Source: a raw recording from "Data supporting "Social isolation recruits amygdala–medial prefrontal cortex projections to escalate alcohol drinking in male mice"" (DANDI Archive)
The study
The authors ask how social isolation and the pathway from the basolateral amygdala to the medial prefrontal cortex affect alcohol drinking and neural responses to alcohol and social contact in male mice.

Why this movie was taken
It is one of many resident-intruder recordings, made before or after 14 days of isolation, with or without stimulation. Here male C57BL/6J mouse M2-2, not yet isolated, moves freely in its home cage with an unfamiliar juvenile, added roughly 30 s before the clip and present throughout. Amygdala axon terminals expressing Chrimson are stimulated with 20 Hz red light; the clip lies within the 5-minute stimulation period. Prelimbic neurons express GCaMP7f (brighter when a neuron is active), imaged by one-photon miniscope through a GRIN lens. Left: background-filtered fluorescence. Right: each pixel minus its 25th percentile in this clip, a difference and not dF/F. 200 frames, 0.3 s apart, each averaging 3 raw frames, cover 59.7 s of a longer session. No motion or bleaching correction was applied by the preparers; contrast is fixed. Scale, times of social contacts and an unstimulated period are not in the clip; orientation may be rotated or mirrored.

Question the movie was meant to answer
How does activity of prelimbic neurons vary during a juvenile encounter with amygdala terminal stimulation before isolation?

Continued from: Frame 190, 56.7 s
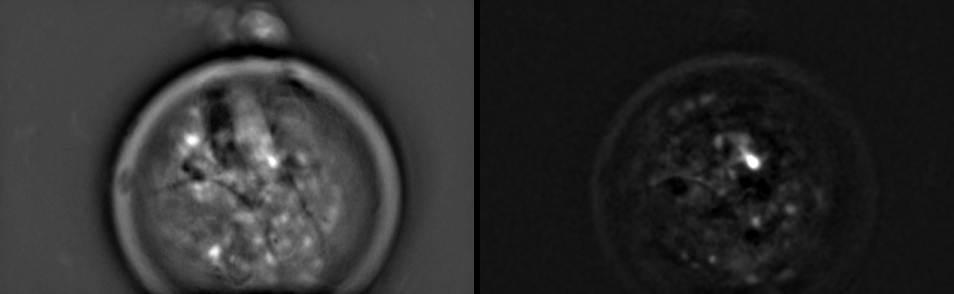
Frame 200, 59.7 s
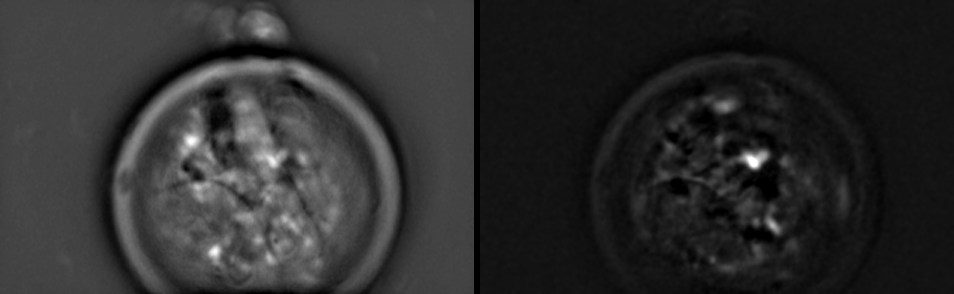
The tapered prelimbic soma keeps its calcium signal to the end of the clip, dimming only slightly, while a second source joins it. A faint spur on the soma at 57.3 s becomes a distinct lobe by 58.2 s, strengthens by 58.8 s and persists, probably an adjoining neuron starting to fire; another dendrite filling with calcium is possible. The arc beside the soma fades by 58.2 s although the curved line is strong then, favouring the neighbouring-cell reading over movement.

Lower down, an elongated source emerges at 57.6 s, peaks around 58.2 to 58.8 s and starts to dim, fitting a short firing bout. It overlaps the site that was active at 0 s and again at 21.0 s, so an earlier cell may be returning. A nearby source rises at 57.3 s and fades within a second. A cell toward the opposite edge has brightened since about 57.9 s and continues through 59.7 s, so movement edges in the last frame are not its only cause.

Across this minute, constant 20 Hz drive accompanied sparse, rotating activity in which several cells fired in separate bouts, rather than a locked population response. Without an unstimulated period or contact times, neither stimulation nor the juvenile can be credited with the pattern.

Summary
In medial prefrontal cortex, spiking lets calcium into neurons and GCaMP7f brightens; amygdala axons can excite pyramidal cells and, in other work, evoke feed-forward inhibition (PMC9803354). Throughout this minute, with 20 Hz terminal stimulation and a juvenile present, prelimbic activity stayed sparse and rotated among cells, several of which fired in separate bouts. Four somata led at 0 s, then another set by 6.0 s, including a central neuron whose dendrite probably filled with calcium at about 8.4 s. One neuron burst at 15.3 s and again near 17.7 s, then faded. Activity was thinnest at about 20 to 25 s. A soma with a tapered process led from 27.0 s, and three more joined it at 30.0 to 31.2 s before their courses diverged by 36.6 s. Recruitment was broadest near 42 s, with about a dozen sources raised. An oval soma then fired repeatedly from about 42.6 to 50.7 s while a cluster rose and faded. A cell that had gone quiet became strongly active by 52.2 s, and the tapered soma returned to lead from 54.0 s to the end. Local circuitry and changing inputs probably shape this turnover.

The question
Partly answered. Under stimulation, individual prelimbic neurons vary widely: some brighten for a second or two, others for about ten, and neighbours can move in opposite directions (15.3 s). Frames at 0, 31.2 and 59.7 s show different active sets; about 24 s is the quietest point and 42 s the broadest. The population never became uniformly active or silent. The clip cannot show whether stimulation or the juvenile caused any of this, because it has no unstimulated period, contact times or post-isolation comparison. Another mouse recorded on a day without stimulation also shows sparse, rotating activity, so the pattern itself is not specific to the stimulation. Cell types are unknown, and the subtraction shows only change relative to each pixel's own low level, so a dark patch can simply be an often-active cell at rest.

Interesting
1. Some cells re-engage after long gaps. The tapered soma (31.2 s) is active again at 59.7 s with the same position and taper, the oval soma (47.4 s) was active at 0 s, and a cell bright at 0 s led again at 25.8 s. Recurring ensembles, perhaps tied to behaviour, could explain this. Fairly sure for the tapered and oval somata, because their positions agree to about a tenth of a soma width and tissue displacement is far smaller than a soma; less sure where cells overlap. Motion-correct, extract cells and test recurrence against shuffled timing and scored contacts.

2. Signals fade slowly, typically taking about 3 s to halve, against about 0.3 s for GCaMP7f in fly visual neurons (PMC10060165). Prolonged firing, or slow clearance from large calcium loads or strong indicator expression, could cause this. Smooth declines, a similar rate in three bouts at one site, and slow fades in the unstimulated recording too favour a share for slow clearance; upward steps, as at 15.3 and 17.7 s, are better evidence of firing. Sure of the slow fade, unsure of its cause. Deconvolve with cell-specific kinetics and record spikes with calcium.

3. A soma low in the field stays bright in the fluorescence view in every frame, yet barely appears in the difference view. It could fire tonically, express much GCaMP7f or be unhealthy. Sure of the brightness, unsure of the cause. Follow it over the whole session, then check GCaMP7f distribution and cell type histologically.

